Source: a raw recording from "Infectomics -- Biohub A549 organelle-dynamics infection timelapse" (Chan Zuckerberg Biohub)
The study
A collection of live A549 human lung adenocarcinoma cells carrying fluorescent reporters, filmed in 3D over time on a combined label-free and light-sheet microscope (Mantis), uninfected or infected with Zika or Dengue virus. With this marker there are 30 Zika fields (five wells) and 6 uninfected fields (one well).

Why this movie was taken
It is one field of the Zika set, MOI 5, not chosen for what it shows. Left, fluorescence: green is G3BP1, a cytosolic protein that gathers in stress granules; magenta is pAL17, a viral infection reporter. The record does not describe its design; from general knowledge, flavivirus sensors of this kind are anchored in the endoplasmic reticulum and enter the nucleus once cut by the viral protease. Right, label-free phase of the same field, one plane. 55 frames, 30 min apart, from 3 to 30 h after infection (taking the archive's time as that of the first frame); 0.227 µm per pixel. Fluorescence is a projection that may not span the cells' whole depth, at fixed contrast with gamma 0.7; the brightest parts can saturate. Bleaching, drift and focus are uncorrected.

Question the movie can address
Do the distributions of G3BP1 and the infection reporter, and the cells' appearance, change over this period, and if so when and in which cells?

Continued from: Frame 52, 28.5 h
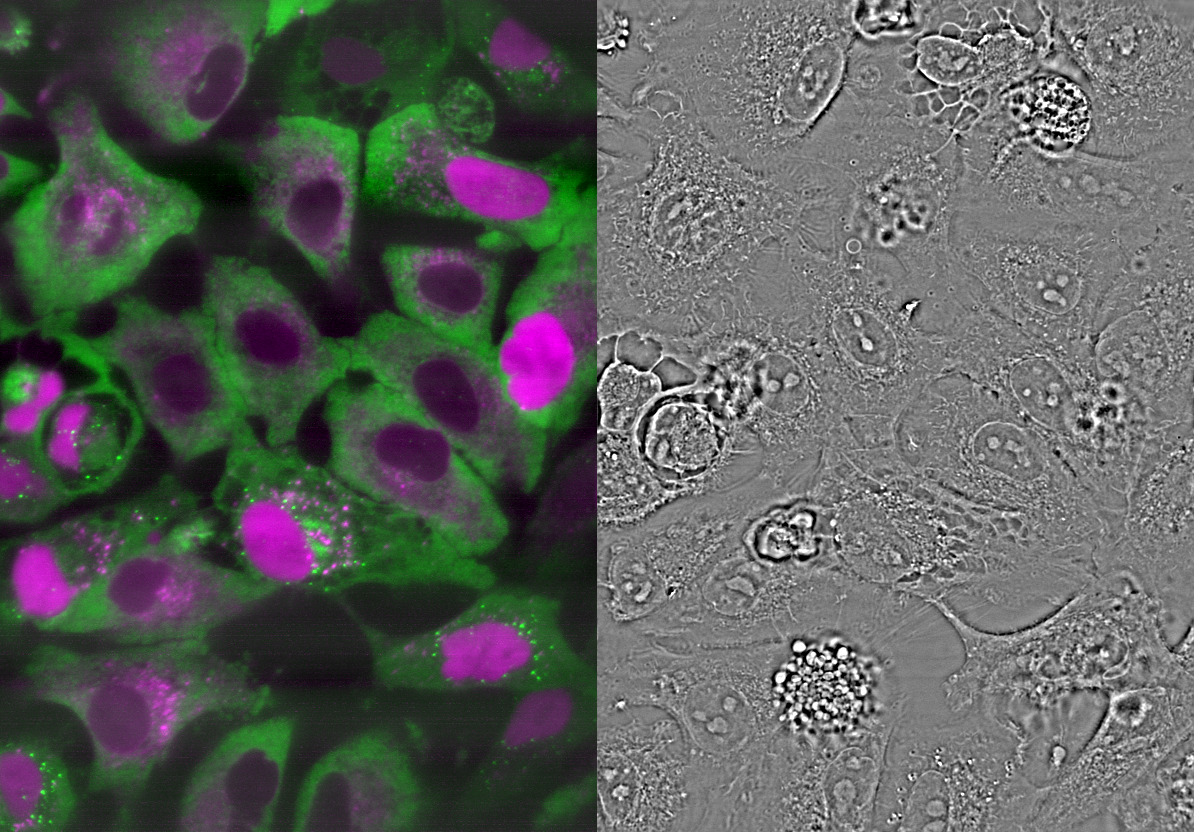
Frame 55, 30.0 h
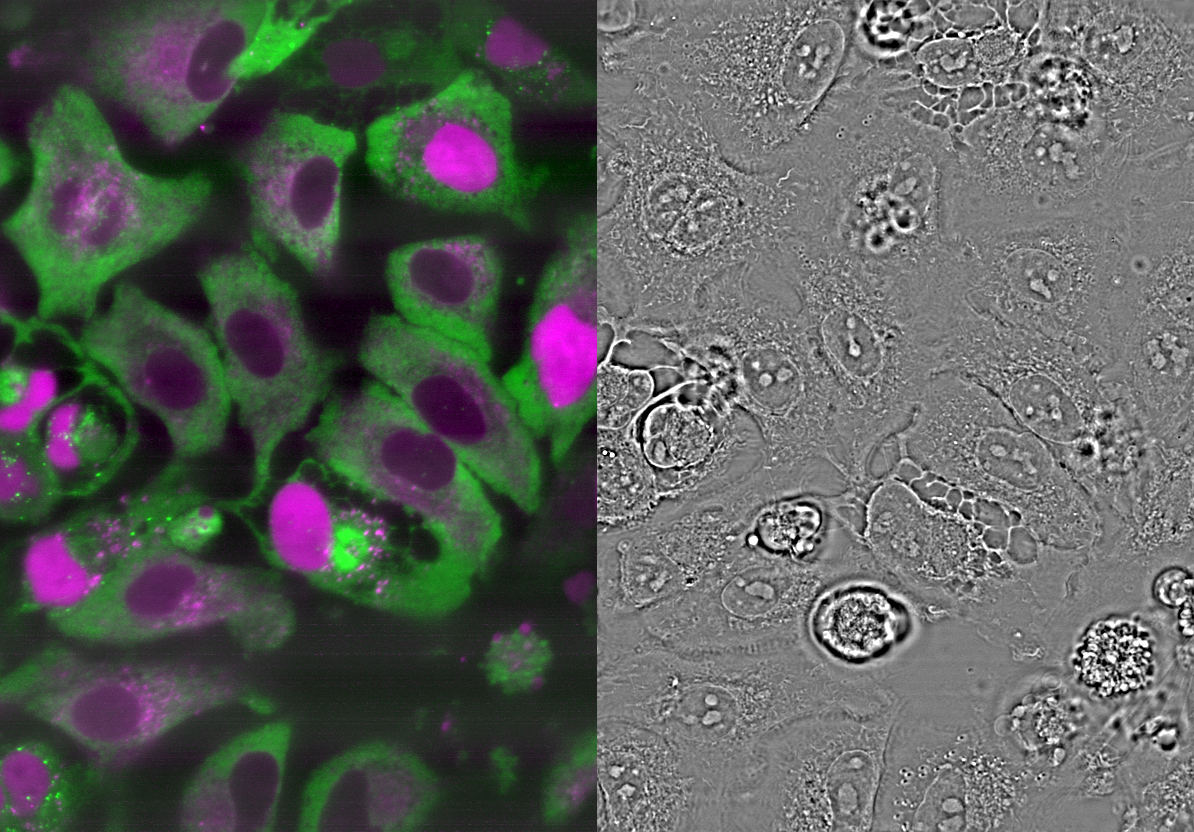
The binucleate cell's left neighbour now follows the candidate's course closely. Its loose perinuclear G3BP1 condenses by 29.5 h into a compact bright patch ringed by pAL17 puncta, while vacuoles divided by thin strands spread along its margin and partly merge. Its nucleus stays sharply bounded and filled, which supports cleavage, then vacuolation and patch formation, as an infection sequence, though the vacuoles' and patch's origins remain unproven.

The bottom pAL17-filled cell takes the apoptosis-like route: attached with G3BP1 granules at 29.0 h, it is blebbed by 29.5 h, its nucleus reduced to several pAL17 bodies. Its lower neighbour, with moderate nuclear pAL17, is lost by 30.0 h, probably also dying. The drifting dead body, now over bare space, carries weak G3BP1 and, at 29.0 h, a pAL17 fragment; by 30.0 h its blebs give way to a smooth round outline, perhaps secondary necrosis.

The central cells end with diffuse G3BP1 and pAL17-poor nuclei, so responses remain strikingly uneven at 30 h.

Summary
These lung cells carry G3BP1, which condenses into stress granules when translation initiation stalls, and pAL17, which probably enters the nucleus once cut by the viral protease. At 3 h most cells have diffuse G3BP1 and pAL17-poor nuclei. One cell already has granules; it dissolves them by 5.5 h and divides at 18 h, its nucleus never filling. From 6 h a non-dividing cell, the candidate, fills its intact nucleus with pAL17, and nuclei in the left cluster and upper right fill by 10 h. A compact, often ring-shaped perinuclear patch containing G3BP1 appears in a left-cluster cell by 9 h, in an upper-right cell by 12 h and in the candidate by 16.5 h, beside indented or curved nuclei. Such cells open large clear spaces, from 10.5 h in the left cluster and from 16 to 19 h in the others. The candidate's patch disperses and the cell blebs and dies at 25–25.5 h; the binucleate cell's left neighbour repeats the sequence up to vacuoles and patch by 30 h. Scattered granules appear from 10.5 h and usually persist for hours. Several cells die by blebbing, while divisions continue to at least 22.5 h. Many central cells end with diffuse G3BP1 and pAL17-poor nuclei.

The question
Yes, all three change, but cell by cell. Nuclear pAL17 rises from 6 h in the candidate (8.0 h frame), by 10 h in several others, and around 20 h in the binucleate cell's left neighbour. G3BP1 takes two forms: scattered granules, and a compact patch beside filled nuclei (15.0, 21.0 and 30.0 h). Vacuolation accompanies filled nuclei (21.0, 30.0 h); the one apparent exception holds little reporter, but its nucleus is several times brighter than its cytoplasm. Two uninfected fields of the same experiment, sharing one well and overlapping, show divisions and a rare dead cell but no sustained nuclear filling, granular cells, patches or vacuoles, while a second Zika well shows filling, granules and patches. Infection is therefore the likely cause, though not proven for any one cell: mitosis also redistributes pAL17, and cells with weak reporter cannot reveal cleavage.

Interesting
1. A G3BP1-rich patch forms beside filled, often indented nuclei, and disperses before or during death in the candidate and the upper-right cell. In other work Zika replication compartments are mostly ring-shaped and lie beside the nucleus (PMC13517270), and G3BP1 is found in replication complexes (PMC6613768). The pattern is certain here, its identity is not; crowded ER remains possible. Staining for double-stranded RNA, NS3 and ER markers, or correlative electron microscopy, would test it.

2. Granules are only loosely linked to nuclear pAL17. In the binucleate cell, the cell right of the central group and the dim left-cluster cell they appear as or after nuclear reporter rises, yet the candidate fills without them, the low-pAL17 cell cannot be judged, and the granular cell at 3 h never fills. This could mean cell-to-cell differences in PKR signalling or viral suppression. I am confident that granules are not obligatory, not of the cause. PKR knockout, an eIF2α-pathway inhibitor and scoring of all the fields would help.

3. Central cells, including products of early divisions, stay pAL17-poor beside heavily affected neighbours. They may have escaped infection, or be protected by interferon, perhaps with relatives sharing a fate. This is suggestive only. Lineage tracking, endpoint viral RNA staining and JAK inhibition would test it.

